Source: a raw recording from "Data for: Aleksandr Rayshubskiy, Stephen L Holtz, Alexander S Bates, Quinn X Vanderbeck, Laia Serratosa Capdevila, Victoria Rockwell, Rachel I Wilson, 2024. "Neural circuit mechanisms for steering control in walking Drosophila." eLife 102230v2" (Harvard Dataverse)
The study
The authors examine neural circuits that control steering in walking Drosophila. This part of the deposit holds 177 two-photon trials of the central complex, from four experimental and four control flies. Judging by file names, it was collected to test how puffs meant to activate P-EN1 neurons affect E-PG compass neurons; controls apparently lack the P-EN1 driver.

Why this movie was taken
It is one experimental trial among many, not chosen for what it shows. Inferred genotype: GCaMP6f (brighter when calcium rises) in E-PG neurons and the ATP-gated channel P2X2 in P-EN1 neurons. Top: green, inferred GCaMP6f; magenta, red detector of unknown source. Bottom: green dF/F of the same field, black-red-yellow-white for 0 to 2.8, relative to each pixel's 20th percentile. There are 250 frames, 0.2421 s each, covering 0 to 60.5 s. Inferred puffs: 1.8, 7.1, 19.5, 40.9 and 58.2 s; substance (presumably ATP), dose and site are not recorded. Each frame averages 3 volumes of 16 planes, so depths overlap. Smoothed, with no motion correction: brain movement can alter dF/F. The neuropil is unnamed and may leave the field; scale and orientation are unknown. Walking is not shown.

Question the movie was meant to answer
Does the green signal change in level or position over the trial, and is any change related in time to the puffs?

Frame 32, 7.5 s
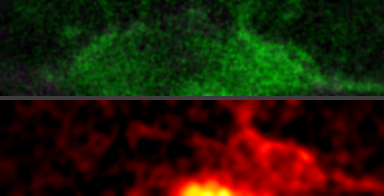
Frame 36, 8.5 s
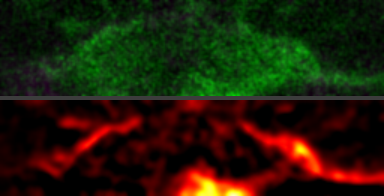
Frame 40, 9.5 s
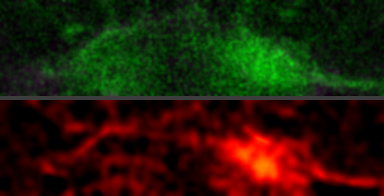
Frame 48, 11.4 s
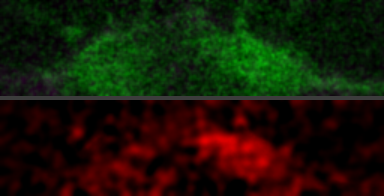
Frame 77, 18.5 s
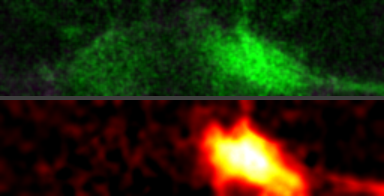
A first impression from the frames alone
The puff-evoked patch is not in quite the same place each time, and its lean may predict where the bump goes next. Seen: after the second puff (7.5-8.5 s) the middle patch is a single focus on the half nearer the usual side, and activity then returns to the usual side. After the third puff it is centred nearer the opposite side, with a second weaker focus further that way at 19.9 s and a shoulder at 20.7 s. The fourth and fifth puffs show a similar extra focus or spread within about half a second (41.3 and 58.6 s). These three responses later move onto the opposite side. The 8.5 and 20.7 s frames are at similar delays after their puffs (about 1.3 s), and the lateral outlines match side to side, so sideways brain shift does not readily explain the offset. Before the third and fourth puffs the usual-side bump also reached further inward than before the second. Inference: the evoked site may depend on the starting bump, as an offset P-EN1 push predicts, or a response past some boundary wedge may be captured by the far side. This qualifies the fixed-site reading in the summary.

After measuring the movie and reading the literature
Puff-evoked compass patch shifts little, predicts nothing
Five puffs lit nearly the same spot of a fly's compass, one of the five giving a patch clearly extended towards the old position, but which way the patch leaned did not reliably show where the compass signal went next.

The test this claim most needs, a regression over all puff trials of the fly with the whole ring and walking in view, cannot be run: few movies open, the ring is cropped and walking is absent. What can be tested goes against the predictive claim.

Seen. E-PG activity usually sits on one side of the cropped ring. A patch at the bottom edge follows 5 of 5 puffs. Its dF/F centroid is 201, 210, 200, 199 and 197 pixels; only puff 2 stands out, because its usual-side edge reaches 251 px rather than 225-228 px. Sideways movement is about one pixel, and the old bump's body has faded by 0.65 s while the extension persists. So 1 of 5 patches is clearly extended towards the usual side. The extra opposite-side focus is clear in puff 5, weak in puff 3 and within noise in puff 4. The starting bump reached further inward before puff 3 but not before puff 4.

Against prediction. Puff 1 resembles puffs 3 and 4, yet activity returns to the usual side. In puffs 3, 4 and 5 the patch drifts towards the usual side before the opposite side lights up, and by 1.2-1.7 s puffs 2 and 3 coincide at 215 px. In fly23_23 the patch lies furthest to the opposite side but activity reappears on the usual side. Both returning cases come about 3 s after the puff, and puff 1 is crossed by brain movement, so they weaken the claim rather than settle it.

Against a strictly fixed site. The 13-21 px range here, the offset patch in fly23_23, and one delayed, sweeping response in fly 19. Fly 19 reaches a common site in 5 of 5 puffs, but with some saturation; fly 22 passes the threshold in 1 of 4 and often starts at the site. The control passes in 1 of 7.

One lead remains: in fly 23 a stronger starting bump goes with a centroid nearer to it (n=6, rho 0.83-0.94, p 0.017-0.058), but not significantly without puff 2, and fly 19 (n=4) is not significant.

Averaging three volumes, summing depths and cutting the patch at the frame edge could alter its apparent width; depth motion and dose are unknown. Cause is untested; P-EN1 drive is inferred from the source.

The source paper, opened, already says the bump tended to jump to the same location in every trial of an experiment; its Figure 4C1 caption suggests trial-by-trial jumps are plotted. Left as new is a modest widening in one puff.

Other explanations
1. Evoked site biased towards the starting bump (about 0.15). For: puff 2 had the strongest starting bump and the largest extension; fly 23 (n=6) rho 0.83-0.94, exact p 0.017-0.058; fly 19 (n=4) same sign, rho 0.2-0.8, p 0.33-0.92. Against: without puff 2 p = 0.08-0.23; fly23_9 alone p = 0.08-0.23; many thresholds and windows; puff 3 began with the bump nearer the patch than puff 2 did (248 against 255 px) yet was evoked further away. Strength was tested, not angle.
2. Residual starting-bump fluorescence as main cause (about 0.1). Unmixed usual-bump weight 0.37 at frame 32, 0.12 by frame 34, but the extension persists. Limits: templates include frames from puffs 3-4, so the fit is partly circular; similar extension residuals occur at frame 14 (0.031, brain movement) and frame 87 (0.028).
3. Stronger or wider ejection at puff 2. Dose unknown; peak amplitude has no consistent relation to centroid in fly23_9 (rho -0.40 to 0.30) and is negative without puff 2 (-0.3 to -0.8). Not excluded.
4. Motion, focus or averaging. Cannot be excluded as a contributor: depths are summed, z motion is unseen, frames 36-37 shift up about 5 px, and the patch is cut by the frame edge, so a change in how much is visible changes its centroid. Sideways shift does not explain frames 32-34.
5. Capture by the far side past a boundary wedge. Puff 1, fly23_23 and the usual-side drift are against it; about 0.05.

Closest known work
Nearest: PMC12279373 (opened), the same experiment; roughly constant jump site, with returns in many but not all trials. Left as new: only the small trial-to-trial widening, clear in 1 of 5 puffs, and an unproven link to the starting bump. PMC5440168 (opened, searched for P2X2/ATP only): P-EN to E-PG velocity integration; no ATP stimulation passage found. PMC12321575 (abstract only): cue weighting in the fly head-direction ring attractor; sensory cues, not stimulation. PMC10881397 (opened at ATP passages): ATP/P2X2 in the bridge, but PFL2 cells. Green et al. 2019, cited for the method, was searched for and not found here.

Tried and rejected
Sideways shift as the cause. Fading bump as the whole cause. Registered dF/F ratio: dominated by low-baseline pixels, centroids compressed to about 185-200, which hides the puff-2 offset; this counts against the offset being method-independent. Registered raw profile keeps it early (puff 2 214.7-218.7), but puffs 3-5 reach 211-218 late. Streak on the right outline as a marker of the same cells: dropped, because that region is also bright before puff 2 (0.15-0.16). fly19 puff 59.3 was left out of the correlation because it is delayed; now reported. fly22 destinations unreliable. fly19 green saturates in up to 17% of site-band pixels (0% in fly 23), which may hide small shifts there. Needed but impossible here: the regression over all puff trials of fly 23 with the whole ring and walking.

